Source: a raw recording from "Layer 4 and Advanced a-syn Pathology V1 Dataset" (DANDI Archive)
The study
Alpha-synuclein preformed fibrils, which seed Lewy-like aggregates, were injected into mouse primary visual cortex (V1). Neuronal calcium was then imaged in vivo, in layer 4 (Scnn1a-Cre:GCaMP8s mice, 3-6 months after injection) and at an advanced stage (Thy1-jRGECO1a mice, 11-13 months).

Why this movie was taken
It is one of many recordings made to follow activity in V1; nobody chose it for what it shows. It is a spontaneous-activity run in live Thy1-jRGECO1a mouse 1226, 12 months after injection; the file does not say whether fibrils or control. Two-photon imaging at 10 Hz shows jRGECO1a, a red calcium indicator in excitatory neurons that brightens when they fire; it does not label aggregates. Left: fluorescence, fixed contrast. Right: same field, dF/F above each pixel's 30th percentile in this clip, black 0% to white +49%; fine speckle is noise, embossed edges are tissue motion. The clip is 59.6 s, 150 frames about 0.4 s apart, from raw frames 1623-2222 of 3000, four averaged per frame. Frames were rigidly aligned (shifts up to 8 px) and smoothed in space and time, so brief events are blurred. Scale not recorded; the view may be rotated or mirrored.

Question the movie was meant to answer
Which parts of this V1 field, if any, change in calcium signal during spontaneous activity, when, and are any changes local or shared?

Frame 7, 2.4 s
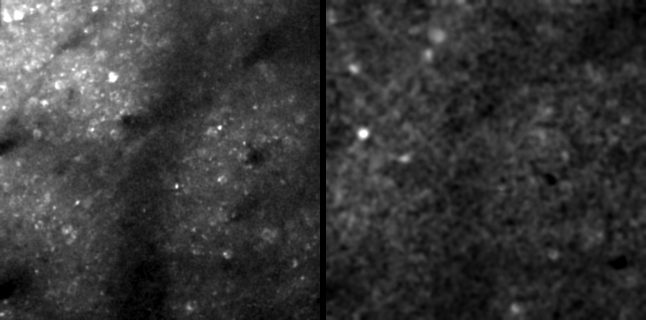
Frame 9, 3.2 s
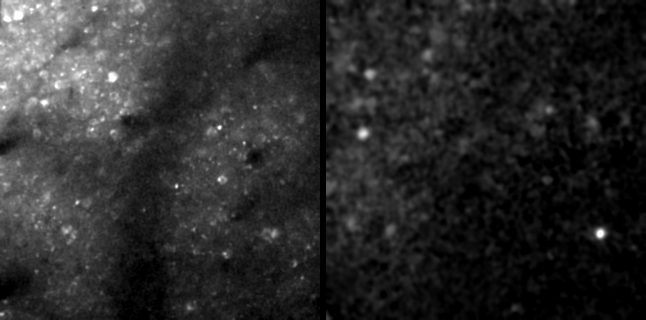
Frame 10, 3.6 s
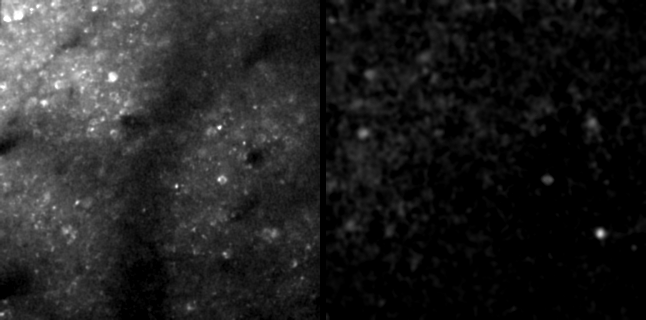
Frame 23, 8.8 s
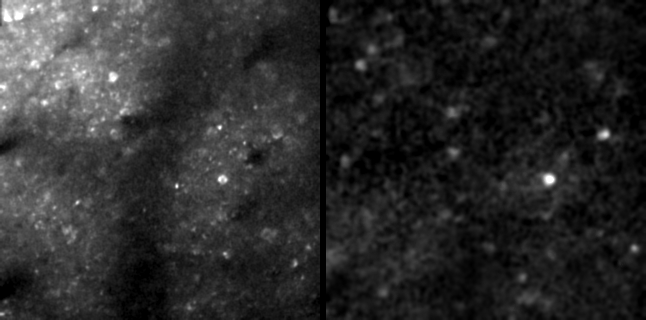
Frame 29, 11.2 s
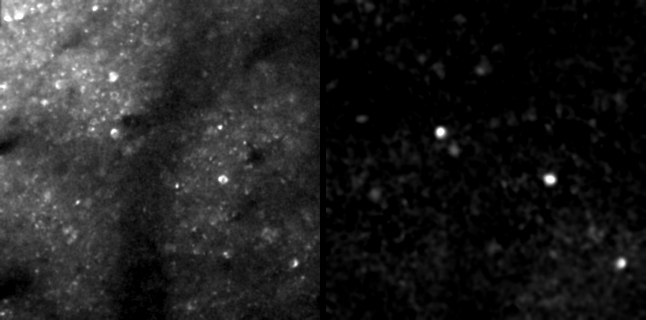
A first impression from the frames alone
The same two separated neurons stand dark together within two widely spaced shared rises. Seen: at 2.4 s and again at 45.2-45.6 s, soma-sized dark spots lie at the positions of these two cells while the surrounding neuropil is raised; both are strongly active at other times. Puncta are sharp at 2.4 s and nearly sharp at 45.2 s, so defocus is a weak explanation. Both also look dark at 54.4 s, but that image is blurred. Inference: the cells may share inhibition or belong to a subset negatively coupled to the population. A caveat is that the display hides negative values in quiet fields, so the cells may be equally low then, and frequent firing can raise their percentile baseline.

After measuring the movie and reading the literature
Two busy neurons look dark between bursts
Two very active brain cells look like dark holes at two moments when the tissue around them glows, but both are as dim or dimmer in some quiet moments, and in most glowing episodes at least one of them is clearly active or near its usual level.

What was tested first, and what came out against me. The baseline account needs the holes to go when each cell is measured from true rest. They shrink but do not fully go. With rest taken as the lowest fifth of quiet frames, 8 of 10 cell-frames are at or above what a resting cell under raised neuropil should show; the corner cell at 2.4-2.8 s is not. A stricter or looser rest gives 10 of 10 or a minority. Across cells, being busy does not reliably predict looking dark. So the cause is only partly shown.

What is seen is solid. At 2.4 s and 45.2-45.6 s the ring-shaped neuron and the corner soma are the two darkest of 71 active spots while the tissue around them is raised. Static bright spots do not dim then, though they do at 44.0 and 54.4 s.

The biology inferred from it fails the first reader's own test. These are the two busiest of 71 cells, active in about half of frames, so a 30th percentile lies above rest. In quiet frames a pause is invisible, since negative values and quiet tissue are both black; in raised frames the same pause looks like a hole. In absolute fluorescence the ring cell is lowest in the quietest part of the clip, and of 59 quiet frames, 10-22 are as low as its dark frames; for the corner cell it is 5-11.

They do not act as a pair. They are uncorrelated with each other and with the background. Of 14 background peaks, both are low in 1, both high in 3, and at least one is high in 9. Both are high at 42.8 s, the start of the very rise in which they later look dark.

One result leans the other way: joint lows cluster in high-background frames over the full clip (p 0.01-0.03 after subtraction). It rests on 2-3 epochs picked after the fact and is absent in frames 1-104, which hold only one of the two episodes.

Processing matters. The per-pixel percentile, the clipping at zero and the one-minute excerpt that sets the baseline can turn an ordinary pause into a hole, and averaging and smoothing stretch it over several frames. The left panel shows the cells are really at low fluorescence, so the pauses are real; their look as suppression is what the display adds.

The record gives no cell-level result and no source paper was found. The nearest paper opened is on neuropil decontamination, and nothing new is left beyond one example. Shared inhibition is untested, and whether this mouse received fibrils is unknown.

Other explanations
(1) Shared inhibition or a subset negatively coupled to the population (about 8%). For: over the full clip, joint lows in high-background frames exceed independent shifts (coefficient 0.7: lowest 20%, 5 vs 1.2, p 0.029; lowest 30%, 9 vs 2.7, p 0.010; lowest 40%, 11 vs 4.9, p 0.032), but in only 2-3 epochs, chosen after seeing them; relative dark frames are commoner in raised than quiet frames (ring 9/30 vs 7/60, corner 15/30 vs 10/60); corner at f7-8 is below the predicted resting level for rest at the lowest 20%. Against: without subtraction p is 0.57, 0.10 and 0.03 at the three cut-offs; frames 1-104, sharp, give p 0.45-1.0 in all 12 settings, though these contain only one of the two episodes; total joint lows are not above chance in any setting. Both are high at the 42.8 s peak, the start of the rise in which they are dark at 45 s. Shared inhibition itself is untested: no interneurons were imaged. (2) Axial motion or defocus (about 7% at 2.4 and 45.2 s, substantial at 44.0 and 54.4 s): static spots do not dim at f7 or f114, but sharpness is reduced at f114 (0.063 vs about 0.070). (3) Ordinary independent pauses with no baseline effect, or noise (about 5% together): the spots are soma-sized and last several frames, so noise alone is unlikely.

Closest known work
Nearest opened: PMC5823956 (FISSA; passages read). Same: soma signal against surrounding neuropil; says subtraction can give negative signals when neuropil exceeds the soma, that its weight must be adjusted for sparse and dense firers, and takes f0 as the 5th percentile. Differs: a method paper, not this display or pair. Left as new: nothing beyond one example. PMC5519560 (passages read): V1 neuropil is strongly modulated, more reliable than nearby somata and coherent to at least 200 um, so quiet somata in raised neuropil are expected; visually driven, OGB/GCaMP6s. PMC8643497 (passages read): fibril-seeded mice, S1 layer 2/3, more spontaneous activity and whisking-related synchrony; different area and question. PMC6557841 (opened by keyword, one passage seen; abstract): cell-type-specific neuron-network coupling in mouse V1. PMC13171287 (abstract only): 'soloists' and 'choristers' in macaque V1/V4. PMC4449271: not in the open collection.

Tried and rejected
Defocus at f7 and f114: not supported by static spots. Anticorrelation with background or between cells: not found. Joint silence beyond chance in frames 1-104: not found; the same test does detect clustering in the full clip. Results against my reading: a lower baseline shrinks but does not abolish the relative deficit (5th percentile: f7 ring 0.09 vs annulus 0.15, corner 0.03 vs 0.14; f114 ring 0.02 vs 0.12, corner 0.10 vs 0.18). My first 'silent-cell' floor used the lowest 5% of other frames, which favours 'at or above rest'; with a 10% floor 8 of 10 cell-frames fall below it and with a 20% floor 9 of 10, though those floors include frames with activity. Active fraction predicts dark raised frames weakly here (rho 0.24, p 0.05) and not in the four other movies, and baseline depth does not predict it across 71 ROIs (rho -0.05), so the baseline account rests on these 2 cells.

